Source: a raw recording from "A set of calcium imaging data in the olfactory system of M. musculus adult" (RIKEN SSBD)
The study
In vivo two-photon GCaMP calcium imaging of the adult mouse olfactory system (sensory neurons, their axon terminals, and mitral/tufted cells), made to compare activity during nasal airflow (natural breathing, artificial sniffing or continuous flow) and during odors at several dilutions.

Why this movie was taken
It is one recording of many, not chosen for what it shows, and may be uneventful. It films mitral/tufted cells, inferred to be their dendrites in glomeruli, in the olfactory bulb of a living mouse. Odor (octylamine 1:100) and continuous airflow in place of sniff pulses are inferred from file labels; the odor itself may be pulsed. A companion recording uses periodic airflow. GCaMP variant is not recorded. Both panels show the same 509 x 24 µm strip (0.66 µm per pixel, enlarged 3x). Top, gray: fluorescence. Bottom: dF/F against the mean of 47-52 s; black no change, red +30%, yellow +80%, white +150% or more, blue -25%, cyan -50%. 207 frames, 0.106 s apart, each the mean of 3 scans, cover 47.0-68.8 s of a 76 s recording. Stimulus times are not recorded; onset near 54 s is inferred from other sampled trials of the series. There is no breathing trace and no motion or bleaching correction; dF/F is blurred (4 µm), without detector-offset subtraction.

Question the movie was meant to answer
Does calcium signal in the strip change around the inferred odor time under continuous airflow, and if so where, when and in which direction?

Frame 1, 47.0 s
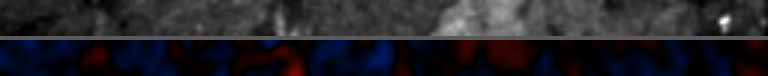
Mitral and tufted cells are the output neurons of the olfactory bulb, and this strip probably crosses their apical dendritic tufts. Each tuft branches inside a glomerulus, where axons of sensory neurons expressing one odorant receptor release glutamate onto it. Periglomerular and short-axon cells shape that drive, and granule cells inhibit the output neurons deeper in the bulb. GCaMP reports the calcium that enters when the dendrites depolarize and fire, so a rise suggests excitation, while a fall below a tonically active baseline can reflect inhibition. Sniffing normally packages this input into pulses. Continuous airflow should remove much of that rhythm, although airflow itself can excite some sensory neurons mechanically. The experiment asks how octylamine, expected near 54 s, changes activity on this steady background.

At 47.0 s the tissue is in its pre-odor reference period. One patch about 60 µm wide has the highest broad resting fluorescence, plausible for a glomerular tuft with dense dendrites, more indicator or higher resting calcium. A compact bright spot farther along could be a cell body or a dendrite cut end-on. The dF/F map shows weak, scattered rises and falls and no strong glomerulus-wide response; spontaneous activity, noise and slight tissue motion cannot be separated in one frame.

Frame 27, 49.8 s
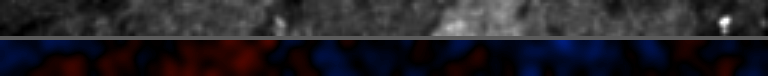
The output neurons remain near their resting calcium level, but three tufts probably fire brief spontaneous bursts well before the expected odor. The broad far-end domain, about 95 µm wide, rises by about 13% at 47.5-47.6 s. A domain about 30 µm wide beside the brightest patch follows at 47.8-48.0 s, rising about 16% and ending by 48.2 s. Then a domain about 75-80 µm wide on the other side of the brightest patch rises 10-12% at 48.6 s and again at 49.1 s. Each rise stops sharply at its domain's sides and leaves the brightest patch nearly unchanged. That confinement suits dendrites sharing one glomerulus, where common sensory input, dendritic glutamate release and gap junctions can synchronize mitral and tufted cells; which of these acted here is unknown. Airflow-driven sensory input could start such events, but so could the bulb itself: in rats, blocking the olfactory nerve left the spontaneous firing of bulb neurons unchanged [PMC3166066].

Elsewhere, changes of a few percent swap places without a consistent direction, including in the far-end domain at 49.8 s, so they need not reflect excitation or inhibition. A later odor response must outlast or exceed these bursts.

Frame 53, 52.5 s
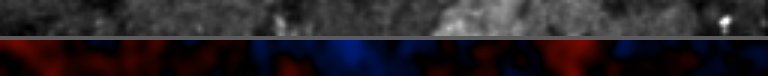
The output neurons go on firing brief, local bursts before the expected odor, and neighbouring glomerular tufts do so at different times. The narrow domain beside the brightest patch sits about 10% below its reference at 50.7 s, rises about 11% for a single frame at 51.1 s, falls back, and is rising again by about 9% at 52.5 s. On the opposite side of that patch, a domain about 75-80 µm wide brightens almost uniformly by 14-17% from 51.9 to 52.1 s, the largest burst so far, then is about 5% below reference by 52.5 s. The narrow domain is low during that burst.

Each domain changes as a unit with sharp sides while the patch between them barely responds, so these are probably separate glomeruli, each with dendrites synchronized internally. Their different timing argues against whole-field motion or one shared airflow pulse, and favours intrinsic bursting or glomerulus-specific sensory input. The dips need not be inhibition: the reference averages bursts with quiet periods, so a silent tuft can read slightly negative. Nothing here yet resembles a sustained response.

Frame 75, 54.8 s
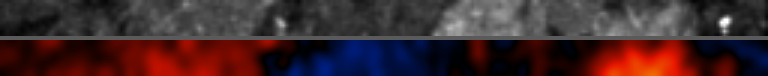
One glomerular tuft now activates clearly, close to the inferred odor onset, and its neighbours begin to move with it, making this the first plausible octylamine response. Its domain, about 65 µm wide and lying between the narrow bursting domain and the compact bright spot, was near reference through 54.5 s. It rises about 8% at 54.7 s and averages about +26% by 54.8 s, reaching about +45% in its most active part, where fine dendritic branches stand out; nothing in this domain had exceeded a few percent before. Sensory axons carrying an octylamine-sensitive receptor probably release glutamate there, depolarizing mitral and tufted dendrites enough to admit calcium.

At the same moment the broad far-end domain averages about +16%, slightly above its largest earlier burst, so it may be starting to respond or merely bursting. The domain beside it, which burst by 12% at 53.5 s, slips to about -8%, within its earlier range, so odor-evoked inhibition is not established. From 53.7 to 54.6 s every domain was quiet, which makes this near-simultaneous change in several glomeruli look like a shared stimulus rather than chance. Only persistence would settle that.

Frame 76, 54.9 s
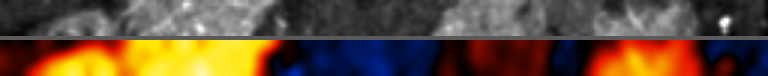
Octylamine now appears to be driving several glomeruli, and their output neurons respond at slightly different times. In about 0.1 s, mean tuft calcium across the roughly 95 µm domain at the far end climbs from +16% to about +87%, while an adjoining domain about 50 µm wide, cut across its edge, rises from about +7% to +57%, with its core near +90%. A curved dark gap separates the two, so they are probably different glomeruli. The tuft that activated first climbs from about +26% to +44%, so its steep phase began about a frame earlier. Different receptor affinities or local circuit delays could produce that stagger; glutamate release onto mitral and tufted dendrites likewise starts at different latencies in different glomeruli [PMC8059884].

The compact bright spot stays in place, and the brightest patch rises by only 7-9%, arguing against motion or a general airflow effect. The domain between that patch and the newly active tufts remains about 8% below reference. Lateral inhibition through periglomerular or short-axon cells is possible, but earlier dips there were about as deep. Persistence is still untested.

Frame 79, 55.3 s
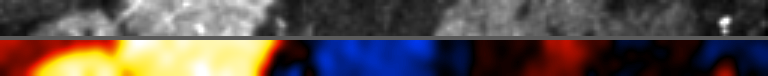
The glomeruli now diverge: two at the far end hold a strong response, while the tuft that activated first falls silent. Mean calcium in the larger far-end tuft reaches about +143% at 55.1 s and is still +123% at 55.3 s; its smaller neighbour peaks near +96%, with a core near +150%, and eases to +84%. Octylamine-driven sensory input is probably sustaining their firing. The first tuft drops from +44% at 54.9 s to reference by 55.3 s, nearly as fast as it rose. It may be cut short by local inhibition, or its sensory axons may fire only a short volley that ends before the slower far-end pair has peaked.

Between the far pair and the brightest patch, one domain about 80 µm wide sinks almost uniformly from about -8% to -16% as its neighbours peak, lower than at any time before. Inhibition recruited through periglomerular or short-axon cells, or a loss of tonic sensory drive, is now more plausible, although a pause in tonic bursting would look similar. The narrow domain beside the brightest patch goes from slightly negative to about +15%, no larger than its earlier bursts, so it need not be responding to odor.

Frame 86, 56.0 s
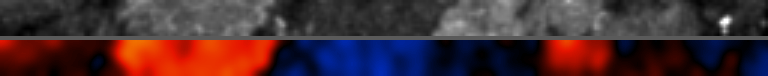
The octylamine response now arrives as a second pulse about 0.6 s after the first, with each glomerulus following it in its own way. The first-activated tuft rises again to about +34% at 55.6 s and is back at reference by 55.9 s. The large far-end tuft dips to about +71% at 55.5 s, peaks again near +95% at 55.7 s, then drops to +35% by 56.0 s. Two successive pulses with the same order, the first-activated tuft leading by about 0.1 s, suggest renewed sensory input rather than passive calcium clearance or independent bursting. Its low value at 56.0 s may be a trough between pulses as easily as the end of the response. The smaller far-end tuft does not join: its calcium falls from +84% at 55.3 s to about +13% by 55.7 s, so its input adapts, or local inhibition cuts its firing off, after one pulse.

The suppressed domain stays at -12 to -17% through peak and trough alike, with no burst like its earlier ones. This persistence strengthens the case for real suppression. The narrow domain beside the brightest patch peaks separately at 55.9 s, near +38%, more than twice any pre-odor burst, and does so as its neighbours fall. It probably responds to the stimulus too, but late in each pulse.

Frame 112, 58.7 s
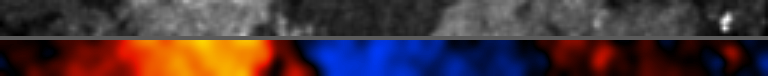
The large far-end glomerulus is being driven in regular pulses, one about every 0.6 s. Its mean dendritic calcium peaks at 56.3, 56.9, 57.5, 58.1 and 58.7 s, at +74, +93, +78, +72 and +55%, and falls between peaks to +20-37%. The first-activated tuft pulses at the same rate but leads by about 0.13 s (56.2, 56.7, 57.4, 58.0, 58.6 s), shrinking from +31% to about +19% and returning to reference each time. A repeat trial under the same conditions peaks at the same times to within about 0.1 s, so an outside clock, not intrinsic tuft bursting, paces the rhythm. Pulsed octylamine on the steady airflow is the likeliest source; small flow changes from the odor valve could contribute. Glomeruli are known to follow odor fluctuations [PMC8127944].

The brightest patch joins weakly, swinging between reference and about -10 to -15% in step with the first-activated tuft. The narrow domain peaks roughly 0.2 s after the large tuft (57.2, 57.8 and 58.3 s), as if late input or release from inhibition drives it. The smaller far-end tuft, quiet until 56.8 s, is held at about +10-20% with little rhythm.

The suppressed domain stays at -13 to -19% with almost no ripple. Tonic inhibition or lost sensory drive fits better than a chance pause.

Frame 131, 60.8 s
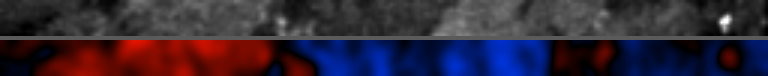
The pulsed drive continues, but the excitation it produces is weakening. The large far-end glomerulus peaks at 59.4, 59.9 and 60.5 s, at about +71, +61 and +51%, with troughs of +20-30% between, and is down to +16% by 60.8 s, its lowest since it activated. The first-activated tuft still leads each pulse (59.2, 59.8 and 60.3 s) but reaches only +14-17%, about a third of its first peak, and dips slightly below reference between. Sensory adaptation would lower the drive to both; glutamate input to these dendrites can adapt over repeated inhalations [PMC8059884]. One trough does not show that the response is over.

The adjacent domain stays at -14 to -19% until about 60.5 s, then eases to about -10% by 60.8 s. Its suppression spans its neighbour's peaks and troughs, so it does not track that neighbour's firing from pulse to pulse. Recruited tonic inhibition or lost sensory input could both do this.

The brightest patch swings with the pulses between reference (59.2, 59.8, 60.3 s) and about -8 to -13%, in step with the first-activated tuft, and is at about -15% by 60.8 s. The narrow domain between them peaks at other phases, near 59.0 and 60.2 s. That alternation needs no mutual inhibition: the two may simply answer each pulse at different delays.

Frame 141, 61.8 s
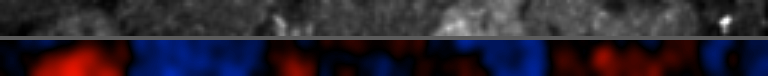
The pulses stop, and the large far-end glomerulus falls silent. Its next peak was due at about 61.1 s, but its calcium instead drops from +16% at 60.8 s to below reference by 61.0 s and reaches about -14% by 61.3 s, its first undershoot since it activated. The first-activated tuft also misses its next pulse and stays within a few percent of reference. Both had answered ten pulses since 54.9 s, so the odor train has probably ended. Inhibition, after-hyperpolarization following strong firing, or lost sensory drive could hold the large tuft's dendrites below their tonic level. The smaller far-end tuft stays at about +15-20% across a sharp border, so the silence is glomerulus-specific.

The long-suppressed domain beside it recovers from about -10% to reference by 61.7-61.8 s. Release from lateral inhibition would do this, as would the return of sensory input the odor had removed; in another study most suppressed mitral and tufted responses came with less glutamate release [PMC8059884], which favours the second.

The brightest patch sinks to about -17 to -21% at 61.0 s, its deepest point, while the narrow domain beside it peaks near +13%. By 61.6 s that half of the patch nearest the suppressed domain is back at reference and the narrow domain is slightly below it. These look like offset responses of opposite sign.

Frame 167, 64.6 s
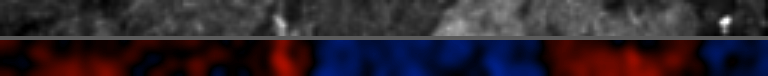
The large far-end glomerulus comes out of its undershoot in steps and returns to its pre-odor calcium level without a strong burst. Its dendrites sit about 5-13% below reference, touch reference briefly at 62.4 s, sink again to -13% by 63.2 s, touch it again at 63.4-63.6 s, slip to about -5%, and stay at or slightly above it only from 64.1 s. Tonic firing therefore probably returns intermittently before it becomes steady, as inhibition or after-hyperpolarization wears off or baseline sensory drive returns; bleaching could not reverse like this. The smaller far-end tuft stays raised, up to +19% near 62.5 s and falling to about +5-10%, so its activity follows separate control.

The neighbouring domain hovers below reference after its first recovery: it dips to about -9% by 62.7 s, touches reference at 63.0 and 63.5-63.6 s, and is at about -7% by 64.6 s. It is low while the large glomerulus is silent, so release from that glomerulus's inhibition explains it poorly; its own loss of drive or inhibition from elsewhere fits better.

The brightest patch stays mildly low, about 5-12% in the half nearest the narrow domain, which gives small bursts of 10-12% at 62.3, 63.6 and 64.1 s. The first-activated tuft stays mildly raised, near +2-10%, without pulses.

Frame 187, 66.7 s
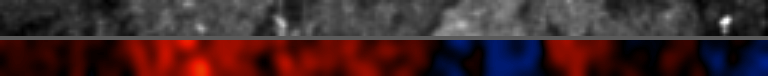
The large far-end glomerulus is becoming active again, well after its strong odor-period response ended. Its dendrites stay within about 5% of reference through 65.6 s, are raised by 8-9% around 65.8-66.1 s, then climb to about +19% by 66.7 s, with small hot spots near +40% that may be thicker dendrites or a few strongly active cells. Returning spontaneous bursting, rebound after inhibition, or renewed sensory drive could cause this.

The long-suppressed domain beside it also emerges. It rises abruptly to about +10% at 65.0 s, its first clear burst since the odor period, while the large tuft barely changes; it is mildly raised near 66.0 s and reaches about +12% at 66.7 s. Those rises resemble its pre-odor bursts. The first shows it can burst without the large glomerulus. The last coincides with it, which makes mutual lateral inhibition a poor explanation; shared input or coincidence fits better.

The narrow structure at the border between these two domains has brightened slowly since 61 s, to about +19% at 66.0 s, including while the large glomerulus was silent, so it seems to follow its own slow course.

The brightest patch stays slightly low, mostly in the half nearest the narrow bursting domain, which rises about 15% at 64.7 and 66.7 s. The smaller far-end and first-activated tufts ease toward reference.

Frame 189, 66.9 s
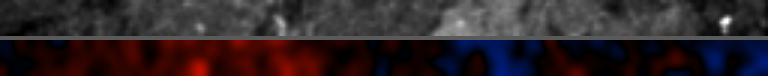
The renewed activity flickers off in two domains at once. The large far-end glomerulus and the long-suppressed domain beside it both hold their raised calcium at 66.8 s, then fall together within about 0.1 s: the large tuft from about +18% to +8%, its neighbour from about +12% to +2% across its whole width. Their output neurons probably paused nearly together, which again suggests shared input rather than mutual inhibition, though one joint burst could be coincidence. The large tuft keeps a small rise, so whether its excitation is ending cannot be told from one frame.

The narrow bursting domain starts falling a frame earlier, from about +15% to +7%, and is near reference by 66.9 s, so its burst ends on separate timing. The smaller far-end tuft does not change, which argues against a shift of the whole field as the cause of the drop.

One compact spot in the large tuft keeps a clearer rise, perhaps a dendrite clearing calcium more slowly. The brightest patch stays slightly low throughout.

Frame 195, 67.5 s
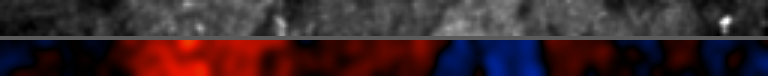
The large far-end glomerulus is still being re-excited, in small repeated rises. Its dendrites rebound from about +8% to +15-18% at 67.0-67.1 s, sag to +7% at 67.3 s, then climb to about +21% by 67.5 s, with a hot spot near +40%. Repeated firing on a raised calcium level suggests returning spontaneous bursting, although renewed sensory drive or rebound excitation remains possible. The rises are irregular and far smaller than the odor-period pulses, so they need no pulsed stimulus.

The long-suppressed neighbour is raised by about 1-6% at 67.0-67.2 s, dips to reference with the large tuft at 67.3 s, and reaches about +9% by 67.5 s. Their shared timing again suits common input more than mutual inhibition. The brightest patch, down to about -13% in the half nearest the narrow domain at 67.1 s, nears reference during that 67.3 s dip. This could be opposing circuit activity, but changes of this size are close to frame-to-frame fluctuation.

The smaller far-end tuft drifts from about +5% to reference and does not join the rise, so re-excitation remains glomerulus-specific.

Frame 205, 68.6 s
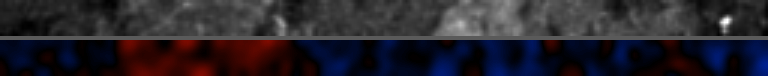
The large far-end glomerulus is losing its renewed excitation in small steps rather than shutting off abruptly. Its mean dendritic calcium eases from about +21% at 67.5 s through +16-20% up to 67.9 s and +11-15% at 68.1-68.4 s, and is near +7% by 68.6 s. Weakening bursts that still outpace calcium clearance would produce this; renewed odor-like drive looks less likely, because the rise stayed far below the first odor peak of about +143% and lacked its 0.6 s rhythm.

The long-suppressed neighbour rises weakly with it at 67.8 s, to about +7%, but otherwise drifts to about -3 to -6% by 68.5 s, so their coupling is loose. A strip about 20 µm wide at their border falls from about +9% to +3% over the same interval. That strip had been raised even while the large glomerulus was silent, so it need not hold that glomerulus's dendrites; a cell or process between the glomeruli is as likely.

The narrow bursting domain is near reference from 67.6 s, yet the brightest patch stays mildly low, about 4-10% in the half nearest it, until it touches reference at 68.4 s. This weakens any link between the two outside the odor period. The first-activated and smaller far-end tufts only flicker around reference.

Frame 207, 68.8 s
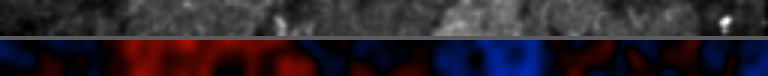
The large far-end glomerulus is still weakly active as the movie ends: its dendritic calcium stops falling and edges from about +7% to +10% by 68.8 s. This could be a small new burst, but the change is within frame-to-frame flicker. The border strip rises from about +3% to +8% and the long-suppressed neighbour only flickers around reference. The brightest patch sinks to about -12% in the half nearest the narrow bursting domain, which is itself barely raised; lower tonic drive or inhibition could explain this, as could slow bleaching or focal drift.

Overall, calcium changed in both directions from 54.7-54.9 s. The large far-end and first-activated tufts answered ten pulses about 0.6 s apart, the smaller far-end tuft answered mainly the first, and the domain beside the large one fell and stayed low until the pulses ended. That timing repeats in a second trial of the same condition, so the stimulus, not spontaneous bursting, drives it. Octylamine is the likely cause, but without a blank trial a flow change at the odor valve cannot be excluded.

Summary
Mitral and tufted cells receive sensory glutamate on dendritic tufts inside glomeruli, while local interneurons excite or inhibit them. GCaMP shows the resulting calcium as domains that change as units, probably separate glomeruli. Before the expected odor, brief bursts of about 10-17% arose in different domains, mostly at different times (47.5-53.6 s), so the tufts were already active under steady airflow, with no common rhythm. Activation began at 54.7-54.9 s in three domains. The large far-end glomerulus peaked near +143% at 55.1 s, then pulsed about every 0.6 s, ten peaks in all up to 60.5 s, on calcium that stayed raised. The first-activated tuft gave ten pulses about 0.1 s ahead of it, shrinking from +44% to about +16% and returning to reference between. The smaller far-end tuft answered the first pulse strongly (+96%) and later stayed at about +10-20%. The large glomerulus's neighbour fell to about -16% and stayed there with almost no ripple until about 60.5 s. When the pulses ended, the large glomerulus undershot to about -14%, recovered in steps by 64.1 s, and was weakly re-excited, to about +20%, from 66.7 s. The brightest patch swung weakly with the pulses, dipped to about -20% at 61.0 s, and stayed slightly low. True fractional changes are larger than these values, because the detector offset was not subtracted.

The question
Yes. Calcium changed around the inferred odor time, from 54.7-54.9 s until about 60.8 s, in both directions and in specific glomeruli. It rose in the large far-end, smaller far-end and first-activated tufts, and later in each pulse in the narrow domain beside the brightest patch; it fell in the large glomerulus's neighbour. The frames at 54.9, 55.3 and 60.8 s show this against 47.0 s as baseline. Sharp borders and shifts of less than 1 µm argue against motion. A second trial of the same condition repeats the onset, the pulse times to within about 0.1 s, the decrease and the undershoot, so spontaneous bursting cannot explain them. Octylamine is the likely trigger; there is no blank trial to exclude a flow change at the odor valve.

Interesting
1. Ten pulses 0.6 s apart appeared although the airflow was continuous. No such rhythm preceded or followed them, and two trials labelled periodic airflow, one artificial sniff per 0.6 s, peak at the same times. An external clock therefore sets the rhythm, most simply odor delivered in pulses. Recording odor concentration and nasal flow would confirm it.

2. Each glomerulus took its own phase: the first-activated tuft and brightest patch led the large tuft by about 0.13 s, and the narrow domain followed it by about 0.2 s, in both continuous-flow trials. The order is clear, its origin is not: sensory latency and delayed release from inhibition are both possible. Imaging sensory axon terminals in the same glomeruli would separate them.

3. The neighbour's decrease was steady while the excitation was pulsed, and it recurs in all four trials. In another study, suppressed mitral and tufted responses nearly always came with reduced glutamate input, with little evidence for lateral inhibition [PMC8059884]. Lost sensory drive is thus at least as likely as inhibition. Glutamate imaging, or local GABA-receptor block, would test this.

4. The brightest patch hardly rises here, but under periodic airflow the same patch pulses to about +40-60% with the same odor label. Flow pattern therefore seems to gate its response; mechanical drive of its sensory neurons is one guess. Airflow pulses without odor, matched in strength, would test it.

